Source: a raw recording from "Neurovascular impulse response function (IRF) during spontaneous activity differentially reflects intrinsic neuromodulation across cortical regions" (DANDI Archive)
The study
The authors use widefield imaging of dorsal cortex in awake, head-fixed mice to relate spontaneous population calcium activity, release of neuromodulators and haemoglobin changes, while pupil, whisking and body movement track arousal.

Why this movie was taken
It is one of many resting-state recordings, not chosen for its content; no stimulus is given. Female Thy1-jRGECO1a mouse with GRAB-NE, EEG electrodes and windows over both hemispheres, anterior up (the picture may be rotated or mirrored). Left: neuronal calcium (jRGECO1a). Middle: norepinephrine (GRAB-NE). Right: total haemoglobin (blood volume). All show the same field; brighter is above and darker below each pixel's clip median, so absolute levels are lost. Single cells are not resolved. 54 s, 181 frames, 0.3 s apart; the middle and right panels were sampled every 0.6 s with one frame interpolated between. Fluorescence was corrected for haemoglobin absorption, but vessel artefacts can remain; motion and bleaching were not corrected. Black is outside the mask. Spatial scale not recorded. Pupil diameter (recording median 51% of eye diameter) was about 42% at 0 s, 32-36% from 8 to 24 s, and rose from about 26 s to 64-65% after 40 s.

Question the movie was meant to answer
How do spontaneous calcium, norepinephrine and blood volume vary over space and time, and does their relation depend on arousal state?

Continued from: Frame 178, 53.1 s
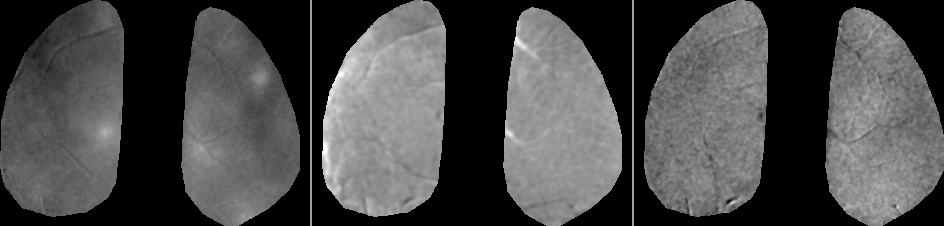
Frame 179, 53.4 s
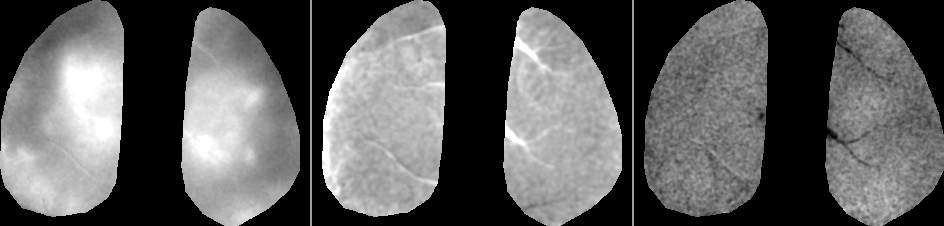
Pyramidal populations through medial and central cortex fire together within 0.3 s, one of the strongest bursts in the clip and probably tied to movement, because average body movement for 52-54 s is the clip's highest. jRGECO1a jumps by about 7% in one hemisphere, from anterior-central to medial-posterior cortex, and about 5% in the other, taking in the medial-posterior patches already active at 53.1 s on both sides. These patches may be where the burst began, but one 0.3 s step cannot show spread. The anterior margins and a lateral band join less, so shared thalamic, callosal or arousal-related drive probably recruits some networks more than others.

GRAB-NE is clearly higher, about 2% above median in both hemispheres with blood volume barely changed, which allows a real norepinephrine rise. The vessels brighten most, however, and those in the less active hemisphere darken in blood volume, so residual absorption or motion contributes. Any true rise coincides with this burst rather than trailing it by 1.5 s, so that order is not fixed.

Blood volume has no rise matching the burst, as expected so soon.

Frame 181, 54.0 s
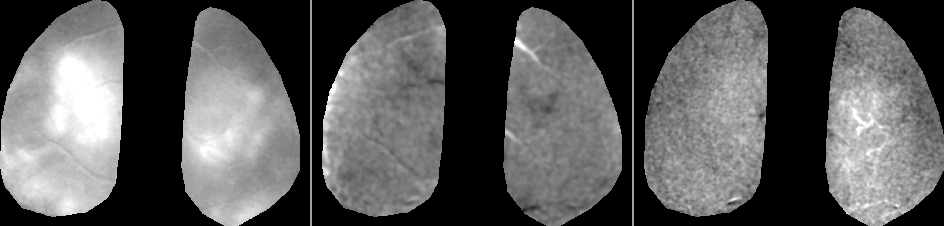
Pyramidal populations in both hemispheres sustain the burst for at least 0.6 s rather than ending it. In the more active one, anterior-central jRGECO1a eases slightly at 53.7 s and is strong again by 54.0 s, with lateral cortex brightening slightly; in the other, activity stays high through medial and central cortex at only a little below its 53.4 s level. Recurrent excitation, continuing thalamic drive or movement-linked arousal probably maintains it, with callosal input helping to keep the sides together while local excitability sets the unequal strength.

Blood volume rises over medial and central cortex on both sides, about twice as much in the less active hemisphere, where fine branching vessels stand out. The branches could be pial arterioles beginning to dilate, since dilation can start within about half a second. The larger rise over the smaller burst again argues against one neurovascular gain for both sides, although this hemisphere's blood volume has swung more throughout; motion may contribute.

GRAB-NE falls by about 2% to near median across both hemispheres, with a dark patch near this blood-volume rise, favouring residual haemoglobin absorption there. The anterior vessel of that hemisphere stays bright, however. With the pupil last reported wide, so brief a rise would be fast for norepinephrine, and GRAB-NE does not follow the pupil at this timescale.

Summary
Cortical blood volume reflects local dilation driven by active neurons and a stronger shared vascular drive; noradrenergic constriction is possible but not shown. With the pupil narrow (8-24 s), pyramidal populations alternated between firing and silence about once a second, often in matching places of both hemispheres, as in the lateral bursts at 15.9 and 22.2 s. Callosal or thalamic input probably paired them. Blood volume followed some bursts locally about a second later (17.1, 21.0 s), but many swings were brain-wide.

As the pupil dilated from 26 s, broader medial-posterior bursts appeared (30.0, 34.8, 38.7, 42.3 s), with quieter intervals and lateral bursts between them. GRAB-NE rose slowly too, from about 1.5% below median at 22-25 s to about 2% above it at 40-44 s, most in anterior-lateral cortex, then eased after about 48 s although the pupil stayed wide. On this slow rise rode swings of a second or two that oppose blood volume. At 53.4-54.0 s, with the clip's highest body movement, another strong medial burst was sustained in both hemispheres.

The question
The movie answers partly. Calcium is regional, often bilateral, and changes within 0.3-1 s. GRAB-NE and blood volume vary more broadly. Local calcium-to-blood coupling is real but modest, strongest at about 1.2 s (correlation 0.36 before 26 s, 0.25 after 30 s; the ranges overlap). Fast GRAB-NE and blood volume oppose each other without a measurable lag (correlation about -0.8), whereas constriction should follow release. This hints at residual absorption. Yet a mutant-sensor recording from another mouse shows almost no fast opposition, and one other GRAB-NE mouse shows the reverse, so the source remains open.

Dependence on arousal is clearest in calcium: the part shared by the whole cortex grows from about a quarter of the variance to two thirds as the pupil dilates. The slow GRAB-NE rise follows the pupil (correlation about 0.75) and mostly survives removing blood volume. However, the mutant sensor also rises by about 1% as its animal's pupil dilates, so only part of this rise can be assigned to norepinephrine, and there is only one transition here.

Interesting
1. Active territory shifts with the pupil: paired lateral bursts (15.9 s) are joined by medial-posterior ones (30.0, 38.7, 54.0 s). I am fairly confident of the pattern, not its cause; lateral pairs return at 43.8 and 52.5 s, and body movement was raised around 38.7 and 54.0 s but not 30.0 s. Test: map bursts against whisking, movement and pupil across many transitions, then silence thalamus or locus coeruleus.

2. GRAB-NE forms ring-like anterior patches, dim at 22.2 s and bright at 43.8 s. They sit in the same places in another recording of this mouse, differ between mice, and show no extra blood-volume change, so they are fixed features, probably uneven sensor expression around injection sites, rather than patterned release. A change in absorption should not depend on sensor amount, so their larger swings may contain true sensor signal. Confidence is moderate. Test: histology.

3. GRAB-NE declines after 48 s while the pupil stays wide. Noradrenergic axons in other mice respond transiently and cholinergic ones more persistently (PMC5105162), so sustained dilation may outlast norepinephrine. Confidence is low. Test: image GRAB-NE and GRAB-ACh in long dilations. By contrast, larger blood-volume rises over the less active hemisphere (17.1, 54.0 s) need no special event: that side swings about 1.5 times more throughout.

